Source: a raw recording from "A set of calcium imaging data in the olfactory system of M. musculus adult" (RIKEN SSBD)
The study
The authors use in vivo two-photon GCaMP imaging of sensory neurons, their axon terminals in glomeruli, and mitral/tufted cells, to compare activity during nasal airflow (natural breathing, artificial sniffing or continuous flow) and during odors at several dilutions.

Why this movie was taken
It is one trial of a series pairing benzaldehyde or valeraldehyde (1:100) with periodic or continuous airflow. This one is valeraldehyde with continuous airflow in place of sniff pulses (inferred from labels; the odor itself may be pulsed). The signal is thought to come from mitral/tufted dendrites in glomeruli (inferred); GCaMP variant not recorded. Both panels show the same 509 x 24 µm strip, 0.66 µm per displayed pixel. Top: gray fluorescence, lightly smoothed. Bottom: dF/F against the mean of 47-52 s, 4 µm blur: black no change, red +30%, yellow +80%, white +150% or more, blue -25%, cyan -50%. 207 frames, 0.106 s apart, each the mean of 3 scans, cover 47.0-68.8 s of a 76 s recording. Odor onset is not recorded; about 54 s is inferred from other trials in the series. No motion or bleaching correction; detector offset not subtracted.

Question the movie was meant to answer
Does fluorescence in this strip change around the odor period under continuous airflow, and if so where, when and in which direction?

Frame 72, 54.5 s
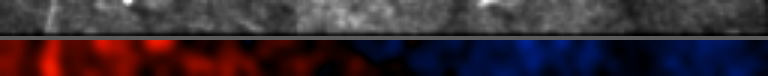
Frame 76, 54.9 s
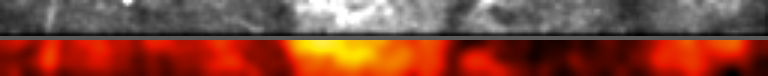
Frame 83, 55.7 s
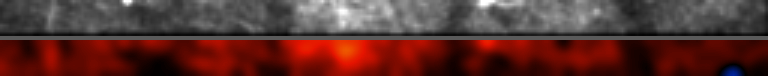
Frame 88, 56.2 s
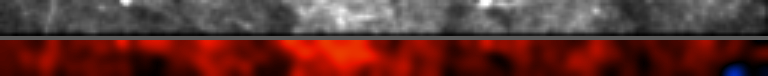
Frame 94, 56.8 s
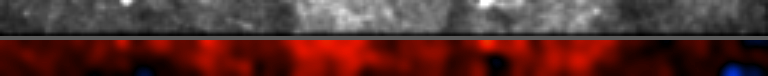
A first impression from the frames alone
Each glomerulus keeps its own phase on the shared rhythm, and the order reportedly changes with odor. Seen: the far dim part leads, the near part and brightest glomerulus outlast it, and the glomerulus beside the very bright process peaks about half a cycle late. At 57.2 and 60.1 s the dim tissue is high while that last glomerulus is patchily at or below rest; at 59.8 s the relation reverses. From the earlier comparison of trials, not these frames: the order repeats with valeraldehyde and differs with benzaldehyde. Established: mitral/tufted timing relative to sniffing can be odor specific. Inference: steady flow removes the mechanical input but leaves an odor-specific phase code on the pulse rhythm.

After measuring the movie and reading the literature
Smell units take turns; order depends on odor
In what appears to be one mouse and one small strip of the olfactory bulb, neighbouring smell-processing units follow a shared 0.6-second rhythm with different, repeatable delays that differed between two odors in all six recordings, including four with steady airflow; this looks like the known effect the experiment was built to study.

What could not be tested comes first: odors were not interleaved among these trials, there is one plane, no valve or breathing trace, no sensory-axon imaging here and apparently one mouse. Cause and mechanism are therefore inferred.

What is seen is real. Under valeraldehyde with steady airflow, the tissue oscillates every 0.60 s and parts of it peak at different moments. After the first cycles, the near dim tissue trails the far tissue by 66 and 58 ms in the two trials, the brightest glomerulus by 124 and 138 ms, and the glomerulus beside the bright process runs nearly opposite (-168, -154 deg). The opposition appears in 15 of 15 sub-blocks of that glomerulus in both trials, but not clearly in the periodic-airflow trial (r = -0.17).

In-plane movement is too small, under 0.1 um sideways and 0.13 um vertically, with working controls. An earlier vertical check had failed its control. Depth movement is not excluded: that glomerulus's fine structure pulses too, as active dendrites or a focus change would.

The odor difference holds in every trial opened. The right-edge glomerulus shifts from about +32 deg in valeraldehyde to about -146 in benzaldehyde. Left-out trials' settled cycles are assigned to the correct odor 42 of 42 times. The independent unit is the trial, however: the true split is merely the best of ten, p = 0.1. Averaging three scans, smoothing and excerpting could blur neighbours together but could not make opposite phases that swap with odor.

The phrase 'keeps its own phase' is too strong. First-cycle lags are far from settled ones (141 against 74 deg for the brightest glomerulus), and first cycles classify 5 of 6.

The interpretation is partly supported. Pulsed odor (inferred) can set the common rhythm by itself. The opposite glomerulus might be suppressed by each pulse or simply respond late; an onset dip in 2 of 3 trials and after-odor elevation in 3 of 3 favour suppression only slightly, since settled signal hardly falls below rest. Nothing tests a code used by the animal.

The nearest paper I opened, PMC6597857, already reports odorant- and glomerulus-specific timing in input and output. The probable source, Iwata 2017, was not opened; PMC12506969 says it reported glomerulus-specific, odor-shifted phase, lost without mechanical drive. What may remain is narrow: in this field, odor-dependent lags persist in 28 of 28 settled steady-flow cycles. The source's Figure 8, judging by the file name, probably addresses this already.

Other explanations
(1) In-plane motion: at most 0.094 um x and 0.13 um y at the rhythm with working controls, i.e. under 1% signal; about 1%.
(2) Rhythmic depth motion: not excluded directly. D's fine structure also oscillates, in phase with D's mean and proportionally more (0.22 vs 0.12 in 148 and 149), which fits active dendrites but also a focus change. Against: D is uniform in 15 of 15 blocks; removing D leaves 42/42; P and E reverse between odors. About 4% overall, about 8% for D.
(3) Recording block or slow plane drift instead of odor: odor is confounded with block in the six trials (144-146 benzaldehyde, 148-150 valeraldehyde). Against: the end of 145 resembles the start of 148 (r 0.76) yet lags differ; E and P lags hold through drift in 144. About 8%.
(4) Long delay rather than suppression in D: about 45%.
(5) Delays already present in sensory axons or from odor transport in the nose: untested and quite likely for 30-140 ms lags.
(6) Response waveform or adaptation: may contribute to small B and C differences, and first cycles show adaptation matters; cannot easily make 150-170 deg changes in P and E.
(7) Breathing or intrinsic rhythm: no breathing trace; little such rhythm before odor in 4 of 4 continuous trials; about 3%.

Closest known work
Nearest opened: PMC6597857, Short and Wachowiak 2019 (passages). Same: odorant- and glomerulus-specific timing of mitral/tufted and sensory input signals, with occasional suppression. Differs: artificial inhalation instead of steady flow with presumed odor pulses. What is left as new against it: only that such lags appear under steady flow.
Nearest overall, not opened: Iwata et al. 2017 (no PMC id found), known through PMC12506969 (passages). Same: glomerulus-specific phase and odor-evoked phase shifts, apparently the same data. Differs: that summary says shifts are lost without mechanical input, whereas lags persist here.
PMC8059884 (passages): odorant- and glomerulus-specific glutamate dynamics, suppression included; differs in signal and inhalation.
PMC12236928 (passages): late-ranked glomeruli's mitral/tufted cells mostly inhibited early; resembles D, but awake and sniff-driven.
PMC7378796 (passages): GCaMP sniff-locking with 75-100 ms calcium delay.
PMC9145232 (abstract only): mitral/tufted cells follow odor pulses to 20 Hz; abstract gives no glomerular order.

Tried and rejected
In-plane motion: rejected in x and, after a failed vertical control, in y. First motion script failed on a library argument. Saturation below 0.1% and no duplicated frames. Processing: averaging 3 scans gives 0.106 s frames, about 5.7 per cycle, well above the sampling limit for 1.66 Hz; the same averaging applies to all regions, so it blurs but cannot create opposite phases. The detector offset lowers dF/F but not phase; I inverted gamma 0.8. Blur can mix neighbours (B, P). The 47-68.8 s excerpt includes rest and odor. Settled windows exclude the first ~1.5 s; including them weakens stability. An airflow clock extrapolated in periodic trials gave odor-dependent absolute shifts (valeraldehyde A -42, C +14, E +15, D -147; benzaldehyde A 138, C 157, P -35, E -47 deg), not used because its frequency error and odor alignment are uncertain. Benzaldehyde C alternates between cycles early (R2 about 0.5; early single-cycle lags to -141 deg), not pursued. Depth motion and unbinned timing are not testable from these files.

